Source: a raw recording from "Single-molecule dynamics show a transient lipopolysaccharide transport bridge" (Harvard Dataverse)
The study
The authors film single dye-labelled subunits (LptA, B, C, D or E) of the machine that carries LPS from the inner to the outer membrane of bacteria (inferred to be live Escherichia coli), under several genetic and drug conditions.

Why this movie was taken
It is one of several recordings of labelled LptB in cells carrying an arabinose-inducible LptC-LptA fusion, made with arabinose (this file, by its name; dose unknown) or without it as control. Grey is LptB, the cytoplasmic ATPase of the inner-membrane complex; tag and dye are unknown, and the labelled subunit is inferred from strain numbers. TIRF lights only the coverslip side of each cell; outlines are not shown. One panel, 150 frames 0.50 s apart (0 to 74.8 s), the start of a 200 s recording; no stimulus during filming. A spot-rich 30.7 µm square, 0.080 µm per pixel, smoothed, with static background subtracted and fixed contrast; the brightest objects saturate. No bleach or drift correction: spots can vanish by bleaching, blinking or leaving the lit zone, the whole field may shift, and some spots may be dye on the glass. Brightness and spot counts cannot be compared between movies.

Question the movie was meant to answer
How long do individual LptB spots stay visible, and do they move or stay in place, when the fusion is induced?

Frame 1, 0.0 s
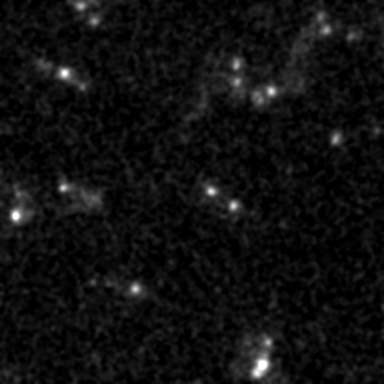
LptB is the cytoplasmic motor of the LPS export machine. In work on E. coli, two LptB subunits sit beneath LptF and LptG in the inner membrane, and their ATP hydrolysis lifts LPS out of that membrane and pushes it through LptC and along LptA, the periplasmic bridge, to LptD and LptE in the outer membrane. A complete bridge ties the motor to the outer membrane. An outer-membrane protein tracked in live E. coli, FepA, stayed within a patch a few tenths of a micrometre across, but the inner-membrane protein TonB was confined too, in a somewhat larger one (PMC5147803). Bridged LptB should therefore stay nearly in place while an unbridged complex can wander farther, yet local confinement alone does not prove a bridge. The experiment probes that link: arabinose induces an LptC-LptA fusion, which could stabilise bridges or interfere with normal ones, and LptB's mobility and dwell should report which.

At the start, labelled LptB appears as roughly twenty compact spots, several lying in pairs or short rows a few micrometres long, consistent with sparse molecules along rod-shaped cells. Sharp spots suggest LptB that moved little during the exposure, probably membrane-bound. Fainter elongated haze around some of them may be fast-moving LptB, molecules deeper in the cell, or autofluorescence. The brightest, saturated spots probably hold several dyes. One frame cannot separate bridged complexes from slow ones, or from dye on the glass.

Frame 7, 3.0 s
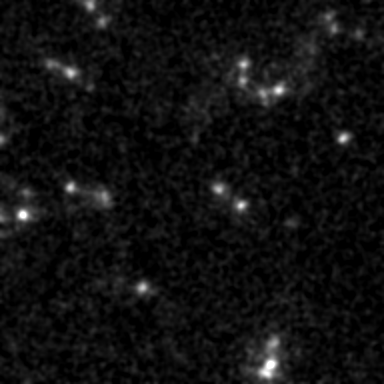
Most LptB spots behave as anchored molecules over these three seconds: nearly every compact spot persists, and pairs such as the one mid-field keep their spacing. All of them shift together by about half a micrometre, mostly in the last half second, so that is stage drift rather than LptB travelling. Staying put fits LptB in complexes bridged to the outer membrane, but dye stuck to the glass would look the same, and three seconds is too short to judge dwell.

A second behaviour appears in the haze along some cells. It redistributes between frames, at times gathering into a spot at one end, as beside the mid-left spot now. This is probably LptB diffusing in the inner membrane, perhaps pausing briefly, which makes pure autofluorescence less likely there. In the tight cluster below the upper pair, one position brightens by 0.5 s, holds for about two seconds, then dims in place. Transient capture and release of LptB could do this, but so could dye blinking.

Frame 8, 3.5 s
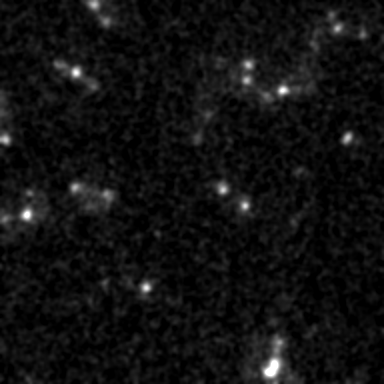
LptB keeps showing two mobility states. The compact spots remain in place relative to one another: the mid-field pair holds its spacing, and the isolated spots all move the same way by about 0.3 µm, so the drift is continuing. No compact spot is clearly lost in this half second.

The looser LptB redistributes. In the mid-left cell, signal gathered at the end away from the compact spot becomes dimmer there, while haze fills more of the region between them. In the upper-left rod, faint signal now extends farther along the axis beyond its bright, steady spot. The gathered patch is therefore probably a brief coincidence or pause of mobile LptB rather than lasting capture. If single molecules really cross about a micrometre in half a second, that is fast for a large inner-membrane complex, so some LptB may be free of LptF and LptG. This is a guess: the haze cannot be resolved into tracks, and blinking could mimic the exchange.

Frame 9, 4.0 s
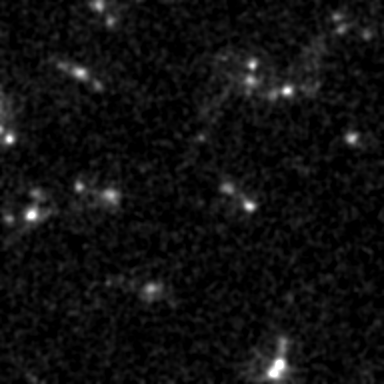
Mobile LptB is probably exploring the mid-left cell without settling. Half a second after spreading along the cell, signal is again concentrated at the end away from the compact spot, and the haze between them has thinned. This return makes a one-off coincidence, my earlier reading, less likely: LptB may repeatedly visit that end or bind there weakly. The patch is broader than a single-dye spot, which fits LptB moving within a small region better than a rigid bridge, although several unresolved dyes or blinking could look the same.

Most compact LptB still looks anchored: the mid-field pair keeps its spacing while the field drifts about 0.3 µm further. Two spots waver within this half second. The isolated spot in the lower part of the field dims by about a third and broadens slightly while staying on the common drift, and the upper member of the mid-field pair dims and broadens as its partner brightens. Opposite changes in neighbours argue against defocus of the whole field; brief local motion or dye flicker would do this, and one frame cannot establish release from a bridge. Drift also brings bright spots into view at the far-left edge, so that LptB may have been held before it could be seen.

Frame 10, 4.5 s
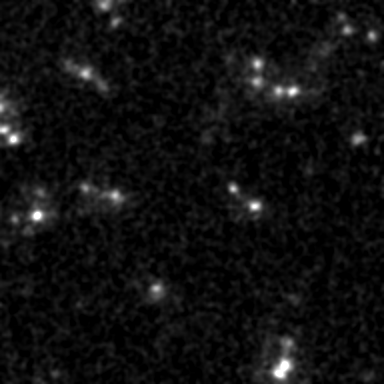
LptB appears to settle in one place this interval. In the cluster below the upper pair, the faint, blurred signal beside the brightest spot becomes sharp and brighter, and it shifts by about a quarter micrometre relative to its neighbours. Slowing or transient capture of a mobile LptB would do this, perhaps at the site that brightened and dimmed earlier. A blinking dye beside a second molecule is equally possible, and the sharpening must persist before it suggests bridging.

The isolated lower spot is compact again and follows the common drift of roughly 0.4 µm, so its broadening at 4.0 s was probably a brief fluctuation rather than LptB loosening. The isolated spot at far right now dims and broadens instead, which warrants the same caution. In the mid-left cell, the end patch persists with a tighter core while faint signal again reaches toward the compact spot, consistent with some LptB lingering there as other copies keep moving. The mid-field pair keeps its spacing, so that LptB still looks anchored.

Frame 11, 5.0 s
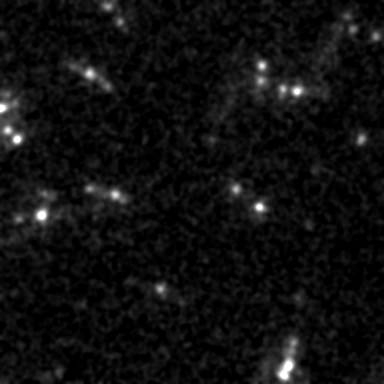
Mobile LptB in the mid-left cell appears to shift inward along the cell and tighten. The end patch becomes a compact spot with a faint shoulder left toward the pole. It fails to follow the common drift of about 0.35 µm, so its distance from the steadier spot shrinks from about 2.4 to 2.0 µm. That is hard to reconcile with one rigid bridge or dye on the glass. It fits LptB slowing within a small membrane region, though unresolved dyes that brighten and dim in turn could shift the peak the same way.

In the cluster below the upper pair, the position that sharpened at 4.5 s keeps its spacing from its bright neighbour but is already dimmer. This LptB stayed for at least one more frame, which weakly supports brief capture without establishing bridging.

The mid-field pair still moves with the drift, as expected for anchored LptB. The far-right spot also persists and is narrower again, so its broadening gives no sign of release.

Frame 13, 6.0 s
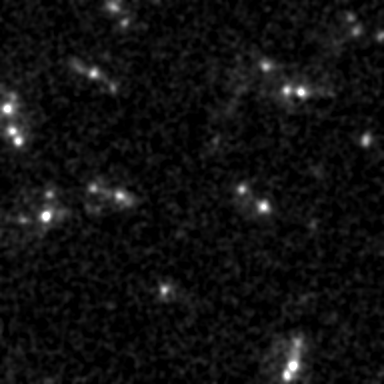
One LptB that had been holding position beneath the topmost spot of the upper-right cluster drops out of view. It is compact at 5.0 s, gone by 5.5 s and still absent at 6.0 s, leaving only faint haze while its neighbours remain. Such an abrupt loss fits one dye bleaching or blinking, or an LptB coming loose and diffusing away; without a trackable spot moving off, bridge release remains a guess. In the same cluster, the LptB beside the brightest spot is sharp and brighter again at its usual spacing, so its dimming at 5.0 s was not departure.

Some compact LptB also has local freedom. At the far-left edge, the lower of two bright spots lags the common drift by about 0.2 µm, mostly in the last half second, which suggests confined movement, though unresolved dyes could shift the peak.

In the mid-left cell, the patch loosens toward the pole, then tightens about 2.2 µm from its steady partner, consistent with LptB lingering there.

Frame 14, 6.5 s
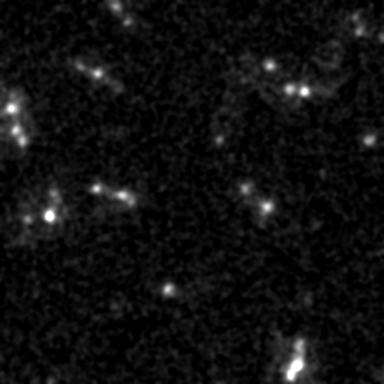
Loosely held LptB redistributes along two cells. In the upper-left rod, the compact spot at one end spreads into dim haze while signal at the opposite end tightens, with the bright central spot following the common drift of about 0.3 µm. This fits one LptB starting to move as another slows. A single molecule crossing the rod, several micrometres past the central spot, is less likely, and blinking could mimic either.

In the mid-left cell, the end patch stretches again: its main peak lags the drift by about 0.15 µm while a second lobe appears about 0.9 µm farther toward the pole. Two or more LptB copies sharing that end explains this better than one, so the earlier inward shifts may partly reflect changing brightness.

At the far-left edge, the lower pair dims but keeps its spacing and follows the drift, so confined movement there gains no further support. The mid-field pair also stays put, as expected for anchored LptB.

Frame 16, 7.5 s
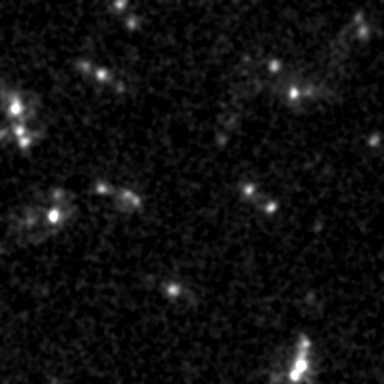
LptB at one position in the upper-right cluster is largely lost: the brighter member of the lower pair fades through an intermediate level at 7.0 s to a faint remnant by 7.5 s. That graded loss fits several dyes bleaching or blinking in turn, or some LptB leaving. Its partner shifts about 0.25 µm sideways to the common drift, mostly by 7.0 s, then becomes sharp and bright. Transfer of LptB between the two positions, over a micrometre apart, is possible, but no spot can be followed across. The partner's shift argues against dye fixed to the glass and favours looser confinement, unless unresolved dyes moved the peak.

In the mid-left cell, the end patch resolves into two similar peaks about 0.9 µm apart that follow the drift, supporting at least two LptB copies there. In the upper-left rod, the end signals brighten and dim alternately around the steady central spot, so the apparent exchange at 6.5 s was not lasting settling. The mid-field pair remains anchored.

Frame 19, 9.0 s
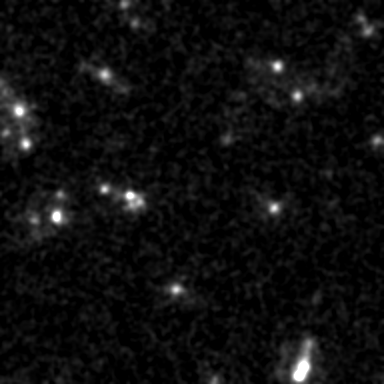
Two long-held LptB signals end here. The upper member of the mid-field pair, steady since the start, becomes dimmer and broader at 8.0 s and is lost by 8.5 s, leaving faint haze beside its unchanged partner. The middle spot at the far-left edge fades at 8.5 s and is gone by 9.0 s while its neighbours persist. Bleaching partway through a frame would explain the dimming. The broadening of the mid-field spot hints that its LptB loosened first, but no spot can be followed away, so about 8 s is a minimum stay for that one.

In the upper-right cluster, the LptB that brightened by 7.5 s blurs to near haze by 8.5 s, then is sharp again about 0.25 µm off the common drift. Brief motion and re-confinement, or replacement by another copy, fits better than dye on the glass.

In the mid-left cell, the inner peak brightens sharply and a third lobe appears, suggesting three or more LptB copies there, some still mobile.

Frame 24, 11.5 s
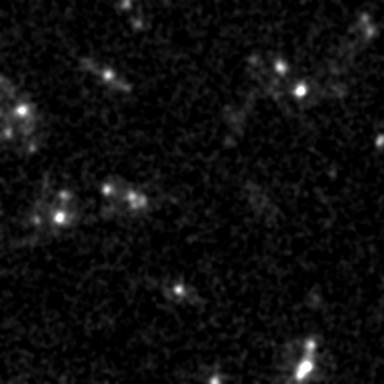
Another long-held LptB signal ends. The surviving member of the mid-field pair dims at 9.5 s and is gone by 10.0 s, leaving faint diffuse haze along the likely cell axis through 11.5 s. Mobile LptB could produce this haze, but its source and the cause of the loss remain unresolved. The stay was at least 9.5 s, and bleaching explains an abrupt end as well as release does.

Elsewhere LptB looks loosely held. At the far-left edge, the lower LptB fades mainly from 10.0 to 11.0 s while its peak moves about 0.5 µm relative to its steady neighbour. It may be slowly escaping, or a bright dye may be bleaching beside a dimmer one. The lower LptB in the upper-right cluster stretches at 10.5 s, then re-forms about 0.4 µm nearer its partner and brighter, supporting motion followed by re-confinement.

In the mid-left cell, the brightened inner peak dims by 10.0 s, so that gain was transient. Its supposedly steady partner blurs, then sharpens again, making rigid bridging there less certain.

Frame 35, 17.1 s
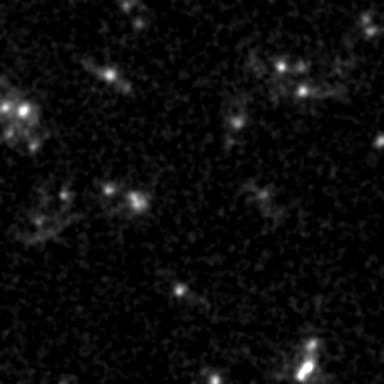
LptB is being both lost from long-held positions and newly held at others. In the group just left of the mid-left cell, the brightest LptB signal stays sharp through 13.6 s, drops to a dim remnant in place at 14.1 s and is gone by 15.1 s, while two fainter neighbours persist. Dimming without displacement favours bleaching of one or more dyes over release, though haze remains around the site.

In the upper-right cluster, an LptB spot absent at 12.6 s appears by 13.6 s and holds its place through 17.1 s, at least 3.5 s. Capture of mobile LptB fits, as does a dye recovering from a blink. By 17.1 s a spot has also formed within a hazy rod near mid-field, and another at the far-left edge; both are too new to call settled.

The mid-left patch keeps rearranging within about a micrometre without spreading away, which supports several loosely confined copies. The upper-left rod's central LptB stays anchored, now with little drift.

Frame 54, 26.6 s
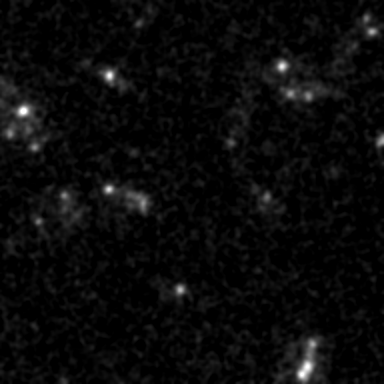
LptB now separates more clearly into a long-held and a briefly held population. With drift almost stopped, the central LptB in the upper-left rod, the topmost in the upper-right cluster, the isolated lower one and the mid-left compact partner stay in place, as do the far-right-edge spot, the lower-right group and the pair at the upper-right corner; their minimum stay is now about 26 s. The brightest far-left spot also stays, but drift brought it into view only near 5 s, so its minimum is about 22 s. This suits bridged complexes, though dye on the glass is not excluded.

Elsewhere holding is short. The new far-left spot does not outlast 17.1 s as a compact spot, while the one in the hazy rod stays within a few tenths of a micrometre until about 24.6 s. In the upper-right cluster, the bright lower LptB vanishes by 18.6 s, leaving haze along the rod, where two dimmer spots form by 25.1 s and remain at 26.6 s. The topmost spot's neighbour also disappears by 18.6 s, returns at the same place from about 21.6 to 24.6 s, and is lost again. Blinking explains that repeat most simply; rebinding at one site is possible.

In the mid-left cell, the inner part of the patch flares near 18 s and fades by 20.1 s, while the outer part keeps its position; at 25.1 s a faint band reaches the compact partner, consistent with mobile LptB spreading between them.

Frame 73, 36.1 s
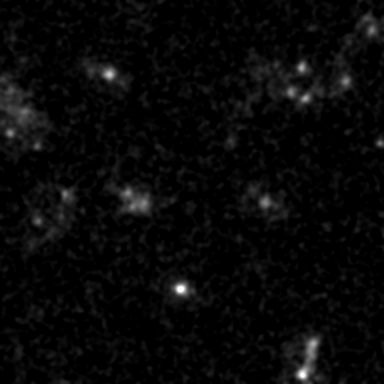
Several long-held LptB signals end here. The brightest one at the far-left edge and the topmost one in the upper-right cluster are sharp at 28.1 s and gone by 29.1 s, after about 23 s in view and at least 28 s. The middle of the lower-right group, already weaker at 26.6 s, falls again by 28.6 s, leaving compact LptB at its two ends about 2.6 µm apart. The far-right-edge spot loses about 40% of its brightness in place near 32 s. Bleaching of one or more dyes explains such abrupt steps most simply; haze around the far-left site was there before, so release is not shown.

New holding also occurs. In the rod that lost the mid-field pair, a compact LptB spot forms by 26.6 s and persists to 36.1 s while wandering over about half a micrometre, which fits loose confinement. In the upper-right cluster, a spot about 1.6 µm from the lost one is weak at 29.6 s, absent near 31 s and visible from 33.1 s. One member of the lower pair also fades near 31 s and returns while the other stays. Repeated capture or blinking fits.

The mid-left compact partner dims briefly at 28.6 s, is sharp again in place at 29.1 s, and is lost by 34.1 s. At least 33 s in one place suits anchoring, and the dip is most simply a blink.

The isolated lower LptB stays put for at least 36 s but brightens by 29.1 s, perhaps through a second copy or dye recovery.

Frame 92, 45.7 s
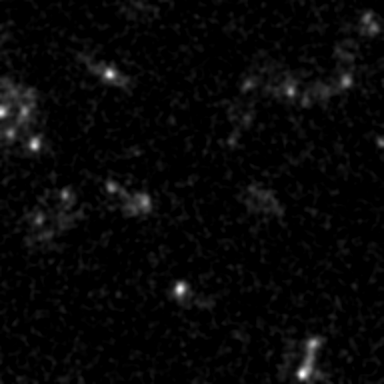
LptB becomes concentrated at a few sites in the far-left group while diffuse LptB persists around them. The faint lower spot brightens by 39.2 s, moves about 0.4 µm relative to 37.7 s by 41.2 s, and stays within a few tenths of a micrometre through 45.7 s. With the field nearly still, that shift suits loose confinement better than a rigid bridge, though a second dye beside the first could move the peak. Another spot appears at the edge by 42.7 s and lasts at least 3 s, through capture or dye recovery.

The mid-field rod shows the opposite: its compact LptB is gone by 37.7 s, while shifting haze persists, consistent with mobile copies that do not settle. In the upper-right cluster, a spot first seen near 36 s holds its place to 45.7 s, while one of the two steady spots at the corner is lost by 41.7 s after at least 41 s. In the mid-left cell, the outer part of the patch keeps peaking near one position. A spot also reappears by 44.7 s near the site of the lost compact partner and moves about 0.3 µm toward it by 45.7 s, more like a mobile copy slowing than that dye recovering.

The upper-left central and isolated lower LptB keep their places, extending their minimum stay to about 46 s. The lower one dips after 39.2 s but stays brighter than before 28 s, so most of its gain lasted.

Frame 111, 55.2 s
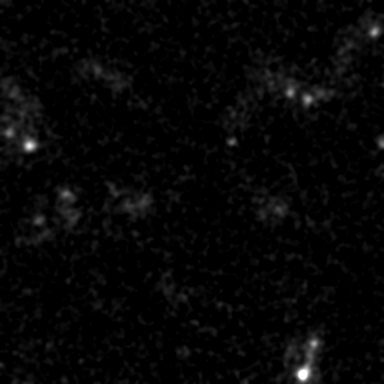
Two more LptB signals that had held since the start end here. The isolated lower one is sharp at 45.7 s and gone by 47.2 s; the central one in the upper-left rod stays put through 50.7 s, dims, and is lost by 52.2 s, so their minimum stays are about 46 and 50 s. The second steady spot at the upper-right corner is also lost by 50.2 s, leaving LptB that wanders a few tenths of a micrometre around that end. Bleaching explains the abrupt losses most simply. Haze remains along the upper-left rod, but it was there before, so it does not show release. Other original sites persist: the far-right edge, the lower-right pair, whose lower member brightens near 51 s, and the upper faint spot left of the mid-left cell.

Shorter holding continues. In the upper-right cluster, the LptB held since about 36 s disappears by 47.2 s, while one member of the central pair, unsteady before, persists from 47.2 to 55.2 s. A third lasts only around 48.7 to 50.7 s. Capture of mobile LptB or dye blinking fits these. The far-left lower LptB shifts about 0.25 µm by 47.2 s, then brightens and largely stays, again suggesting loose confinement or a second dye.

The outer part of the mid-left patch tightens at 52.2 s and is lost by 54.8 s, after peaking near one position for about half a minute. That suggests one copy held there or one site visited repeatedly.

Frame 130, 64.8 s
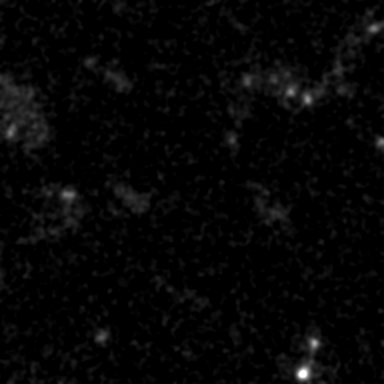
LptB is lost abruptly from two long-held sites. In the far-left group, the bright lower spot, loosely held there since about 41 s, is sharp at 58.2 s and gone by 60.2 s, a stay of at least 17 s. Its fainter neighbour remains to 64.8 s, so local defocus is unlikely. Haze reaches the vacated site afterward, but its copies cannot be traced to the lost spot; bleaching remains the simplest cause. Beside the mid-left cell, the lower-left LptB keeps its brightness and stays compact to about 61 s and is gone by 61.7 s, after about 58 s in view. A single-step loss without earlier spreading fits bleaching better than loosening.

New holding also occurs: an isolated lower spot, faint from about 57 s, is clear by 60.2 s and lasts at least 4.5 s. With little haze around it, dye on the glass is as plausible as capture of LptB.

The central upper-right pair and the lower-right pair keep their spacing for this interval, as anchored LptB would, although the lower member of the latter dims from about 57 to 59 s and recovers in place, probably by dye flicker. The upper-left rod keeps shifting haze without a bright replacement, consistent with mobile copies, although autofluorescence may contribute.

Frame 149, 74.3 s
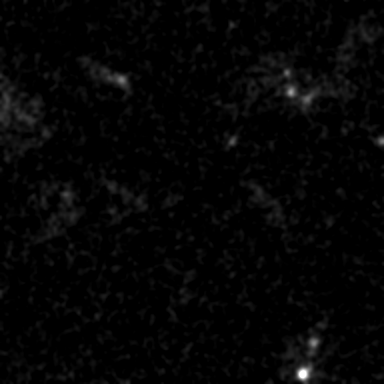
LptB is again lost from several held positions while mobile copies gather elsewhere. Beside the mid-left cell, the faint spot present since the start is lost by 65.8 s, a stay of at least 65 s. In the far-left group, the last compact spot, in view since about 7 s, is sharp at 67.8 s and gone by 69.3 s, leaving shifting haze. The isolated lower LptB lasts through 72.8 s but is absent at 74.3 s, a stay of at least 12.6 s. Bleaching or blinking would explain all three. The LptB at the upper-right corner shifts about 0.5 µm by 67.8 s before disappearing by 69.3 s, so it probably moved locally rather than being rigidly bridged.

New holding appears in the upper-right cluster: a spot visible by 67.8 s brightens by 71.3 s, then dims by 74.3 s, through brief capture or dye blinking. In the upper-left rod, haze tightens toward one end between 71.3 and 74.3 s, making pure autofluorescence less likely there.

The central upper-right pair and the lower-right pair keep their spacing, although one central member ends dimmer and broader. These still suit anchored LptB, with dye on the glass not excluded.

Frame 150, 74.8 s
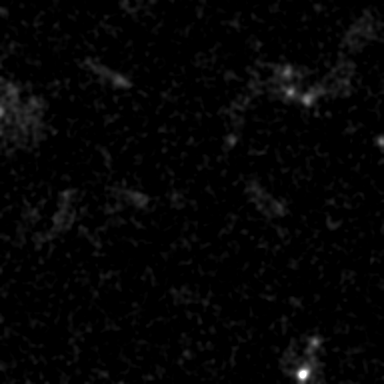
LptB changes little in this last half second, and the compact spots act as held molecules. The lower-right pair, the far-right-edge spot and the central upper-right pair keep their places. The central member that had broadened at 74.3 s is compact and brighter again at the same spacing of about 1.4 µm, so its broadening was a fluctuation, not loosening before release.

The looser LptB redistributes within cells. The tightened signal at the end of the upper-left rod dims and stretches along the axis, so any pause there was brief. Haze in the far-left and mid-left cells rearranges without a lasting spot, probably mobile copies plus noise.

Over this segment, LptB showed holding from less than a second to the full 75 s, often with local motion, beside a mobile pool. The far-right-edge spot and both lower-right spots were occupied from the first frame to the last. Bleaching makes these stays lower limits, and without the uninduced control they cannot be attributed to the fusion.

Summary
In other work, LptB hydrolyses ATP beneath LptF and LptG to push LPS through LptC and LptA toward the outer membrane. A completed bridge should hold LptB nearly in place, while unbridged complexes can diffuse farther in the inner membrane. Here LptB showed both behaviours. At 0 s about twenty compact spots were visible, and most kept their spacing while stage drift carried the field about 3 µm in 9 s and then almost stopped. Other LptB formed shifting haze along several cells. The mid-field pair was lost by 8.5 and 10.0 s. The topmost upper-right spot lasted about 28 s, the mid-left compact partner 33 s, the isolated lower one 46 s and the upper-left central one 50 s. A fainter spot beside the mid-left cell lasted 65 s, and the far-right-edge and two lower-right sites stayed occupied throughout. New spots appeared and vanished within seconds to tens of seconds; the central upper-right pair formed by 25 s and was still present at the end. By 74.8 s few compact spots remained, with haze along several cells.

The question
The movie answers partly. Individual spots stayed visible from less than a second to the full 75 s. Several of the long-lived ones stayed within about 0.1 µm once drift was removed, such as the upper-left central, isolated lower and far-right-edge spots. Others moved by 0.2–0.5 µm relative to neighbours, such as the far-left lower spot and the one at the upper-right corner after 47 s, and a mobile pool remained. Most long stays ended within a frame or two, as bleaching would produce, and total spot signal fell several-fold. Bleaching, blinking and spots already present at 0 s or carried into view by drift therefore make most durations lower limits, and glass-bound dye may mimic anchoring. Two uninduced recordings from the same set also contain spots held for over 70 s beside shorter-lived ones, so long holding does not require induction, and nothing here can be attributed to the fusion without measuring many cells at matched bleaching.

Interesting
First, LptB in the mid-left cell keeps occupying one end. The outer part of its patch peaks within about 0.1 µm of one position from about 20 to 54 s, while the inner part flares and fades. One copy may be held there beside mobile ones, or one site may be visited repeatedly. Confidence is moderate for a preferred position, low for the cause. Faster tracking with a membrane outline, and LptB that cannot bind LptF/LptG, would test this.

Second, the lower-right group holds several LptB copies. Its saturated middle part is lost in steps near 24 and 28.6 s, leaving two spots about 2.6 µm apart that last to 74.8 s; the lower one brightens near 51 s, dims near 58 s and recovers. Several dyes may sit in one dimeric complex, in neighbouring bridges, or on the glass. Confidence is moderate for multiple dyes, low for clustering. Counting bleaching steps and co-imaging LptD would help.

Third, the rod that lost the mid-field pair regains compact LptB near one place: weakly from about 16 to 22 s, brightly from 26.6 to 36.7 s while wandering over about half a micrometre, and briefly near 58 to 60 s. Repeated capture of mobile LptB or dye flicker could do this. Confidence is low. Varying laser power, with fixed cells as control, would separate dye behaviour from binding.

